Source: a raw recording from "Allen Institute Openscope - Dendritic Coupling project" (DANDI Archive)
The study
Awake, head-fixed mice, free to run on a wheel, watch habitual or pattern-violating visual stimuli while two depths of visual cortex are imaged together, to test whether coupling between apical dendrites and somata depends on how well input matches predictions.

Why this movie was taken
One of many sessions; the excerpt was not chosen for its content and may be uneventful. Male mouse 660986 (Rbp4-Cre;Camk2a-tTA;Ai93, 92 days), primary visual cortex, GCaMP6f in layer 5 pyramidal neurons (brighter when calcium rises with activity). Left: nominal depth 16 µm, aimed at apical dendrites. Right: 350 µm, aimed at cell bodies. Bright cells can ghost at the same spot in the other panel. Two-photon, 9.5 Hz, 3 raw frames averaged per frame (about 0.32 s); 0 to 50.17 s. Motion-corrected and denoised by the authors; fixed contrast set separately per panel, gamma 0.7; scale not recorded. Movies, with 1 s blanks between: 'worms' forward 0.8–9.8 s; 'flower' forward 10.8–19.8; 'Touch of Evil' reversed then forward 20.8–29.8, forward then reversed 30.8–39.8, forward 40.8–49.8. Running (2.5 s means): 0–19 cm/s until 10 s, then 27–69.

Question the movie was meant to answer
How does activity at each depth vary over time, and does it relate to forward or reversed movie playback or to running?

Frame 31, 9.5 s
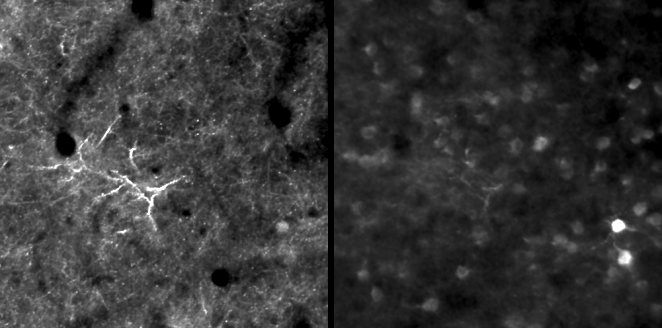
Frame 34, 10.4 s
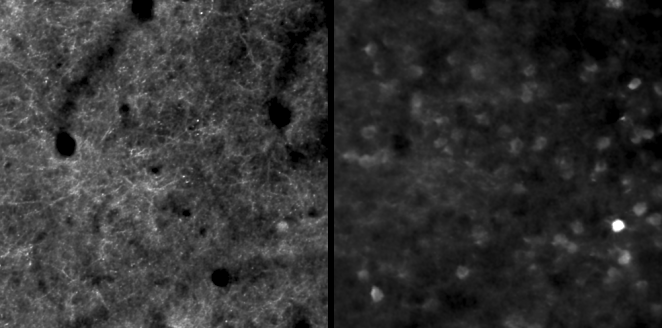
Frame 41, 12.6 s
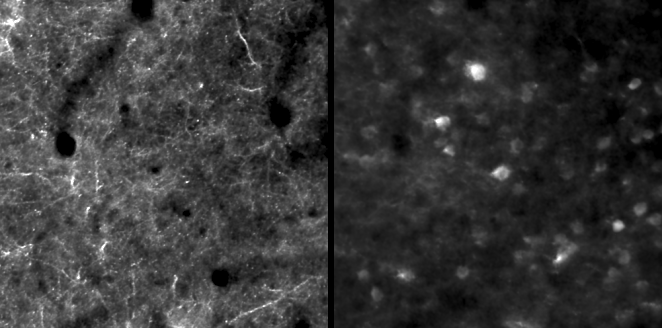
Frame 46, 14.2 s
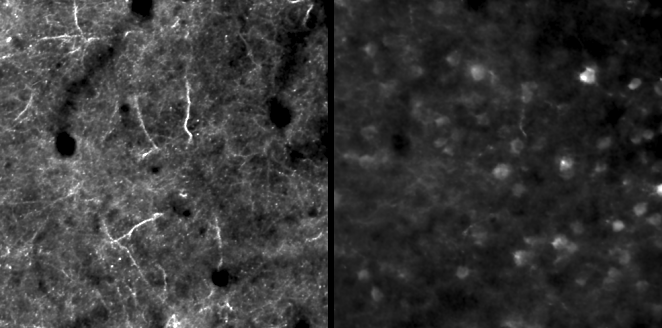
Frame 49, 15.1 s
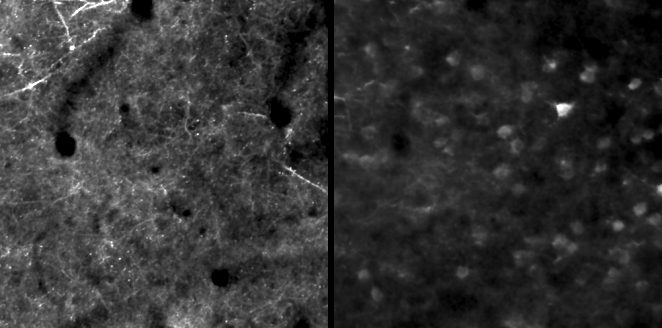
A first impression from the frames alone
Co-active somata and tuft branches keep a near-constant lateral displacement, as expected from slanted apical trunks. Frames: several strong somata light with branches about half a field to their left and slightly up (9.5, 14.2, 19.6-19.9, 32.8, 45.1 s). The sheets suggest another pair: the triangular soma at 15.1-15.5 s and the long arbor beside the upper left vessel. The rule also predicts silence. At 24.3 s three intense somata lie in the left or left-central field, their predicted tufts fall outside the image, and the superficial plane stays nearly quiet. Inference: much apparent soma-tuft decoupling at zero lateral shift could be geometric, from slanted trunks or a tilted optical axis. If so, coupling must be computed between displaced positions.

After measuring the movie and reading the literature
Cell bodies light with dendrites to their left
In six two-depth recordings from four mice, surface dendrites that lit together with a deeper cell body lay to its left, almost half an image away, more often than chance, as if the cells lean relative to the microscope; no single cell was traced from body to tuft.

Missing first: no depth stack or full session is available, so no trunk was traced and the cause is untested. One predicted consequence, that somata on the left should fire without visible tufts, failed: 20 strong events with predicted tufts out of frame had no quieter superficial plane than 26 in frame (p 0.93).

What is seen is an offset in co-activity. After crosstalk subtraction and ghost masking, 106 soma onsets from 66 ROIs were aligned and the superficial onsets around them mapped. One peak lies 148 px left and 54 px up of a 328-px panel, and none of 150 permutations reached its height. With all somata of a frame kept together, the predicted position is 1.98 times expected (0 of 1000), while three mirror positions stay at 0.89-1.07. Shifts chosen elsewhere also work on this movie, less strongly: first half to second half 1.51 (p 0.047), five other movies to this one 1.32 (p 0.045).

The same shift is raised in 5 of 5 other movies, from this mouse and three more (1.37 to 2.66, p 0.007-0.045). Direction is clean in 4 of 5 as to left versus right; other4 shows the mirror position equally. A left-down position is raised in three, so the vertical part is unsettled.

The evidence for individual cells is thin. Of 29 somata with repeated events, 11 have their predicted spot in frame and 4 of those relight branches there more than 90% of other somata do (controls 1 of 16, 1 of 14, 2 of 13). Three cells carry most of it; without the top two the ratio is 1.93, p 0.11. Bootstrap displacement is wide and only 9 of 26 events are convincing singly, so 'near-constant' is not supported.

Leaning trunks are the best account. Vessel holes coincide in both panels, making a panel shift unlikely, and crosstalk acts at zero shift. Co-tuned neighbours with a map offset remain: soma-soma pairs showed no significant offset in any of six movies, but that test is weak. With an assumed 400 µm field the lean would be about 29 degrees, so mounting tilt or curvature may contribute.

Excerpting matters: about 1.3% of the session is seen, so few cells weigh heavily. Averaging limits timing to about 0.3 s. Neither should create a one-sided offset (inference).

The record read does not mention displacement. The nearest paper, PMC6974354, traced each neuron from soma to tuft, so slant was handled cell by cell. What remains new is an untraced population estimate here. That vertical pairing explains apparent decoupling was not tested.

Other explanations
(1) Different, co-tuned or jointly driven cells with a map offset (about 18%). Test run: soma-soma co-activity at the predicted shift, obs/exp 1.07-1.91, none of 6 significant, mirror similar (0.89-2.09). These ratios are mostly above 1 and the test is underpowered in the sparse movies, so it weakens the rival without excluding it.
(2) Uneven layout plus global co-activation (about 6%): both permutations keep the layout; the whole-frame one keeps co-active sets; burst-frame removal leaves 1.95.
(3) Lateral misregistration of the panels (about 5%): vessel holes coincide, unless the holes are steady crosstalk.
(4) Crosstalk or ghosts (<2%): they act at zero shift.
(5) Chance or a few dominant cells (about 4%): real for the repeat-identity test (p 0.11 after dropping two somata), less so for the whole-movie test, which repeats in 5 of 5 others.

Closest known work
Nearest: PMC6974354 (passages opened), semi-simultaneous imaging of soma, trunk and tuft in V1 layer 5, each neuron followed along its trunk and reconstructed from a z-stack. Same: soma-tuft co-activity of layer 5 cells; tracing already handles any lateral displacement. Differs: no population displacement map or tilt statistic in the passages read. What is left as new: an untraced, population-level displacement estimate in this dataset.
PMC10860604 (passages opened): somata and dendrites not from the same neurons; asks for simultaneous multiplane imaging.
PMC10192216 (passages opened): 400 µm/512 px field on another microscope; mentions dendrites vertically traversing planes.
PMC11677229 (passages opened): SCAPE objective set 20-30 degrees off upright so as to be perpendicular to the window; barrel cortex; no displaced coupling.
PMC13345954, PMC13537764 (passages opened): nothing on displacement found.
Beaulieu-Laroche 2019 was not found by search and not opened.

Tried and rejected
Zero-shift peaks in the first cross-correlation of other6 and other4 are residual ghosts that go when the soma position is masked. Circular-shift z values (up to 57) were judged inflated by bursts and replaced by permutations. Somata (182,144), (114,150) and (230,162) share one branch set near (216-224, 66-71); these are discounted as burst-frame coincidences. Clear repeats kept: (252,76) frames 46, 62 to (-191,-27) and (226,256) frames 40, 57 to (-143,-35). My earlier wording that right-side positions show no excess in other sessions was too broad: true pooled (1.06), false for other4 alone (1.41; 1.39). 'No excess at zero shift' is also narrowed to the whole-movie disc test (0.97). The silence rule was tested and rejected. Trunk tracing cannot be done without a stack. Data handling: the excerpt is about 1.3% of the session (480 of 37,415 raw frames), so a few cells weigh heavily; 3-frame averaging (0.32 s) blurs order, so 'zero lag' means within about one frame; the authors' denoising and my ±1-frame window could smear timing; clipping and gamma affect amplitude. None of these should create a one-sided spatial offset (inference). Projection was not used.

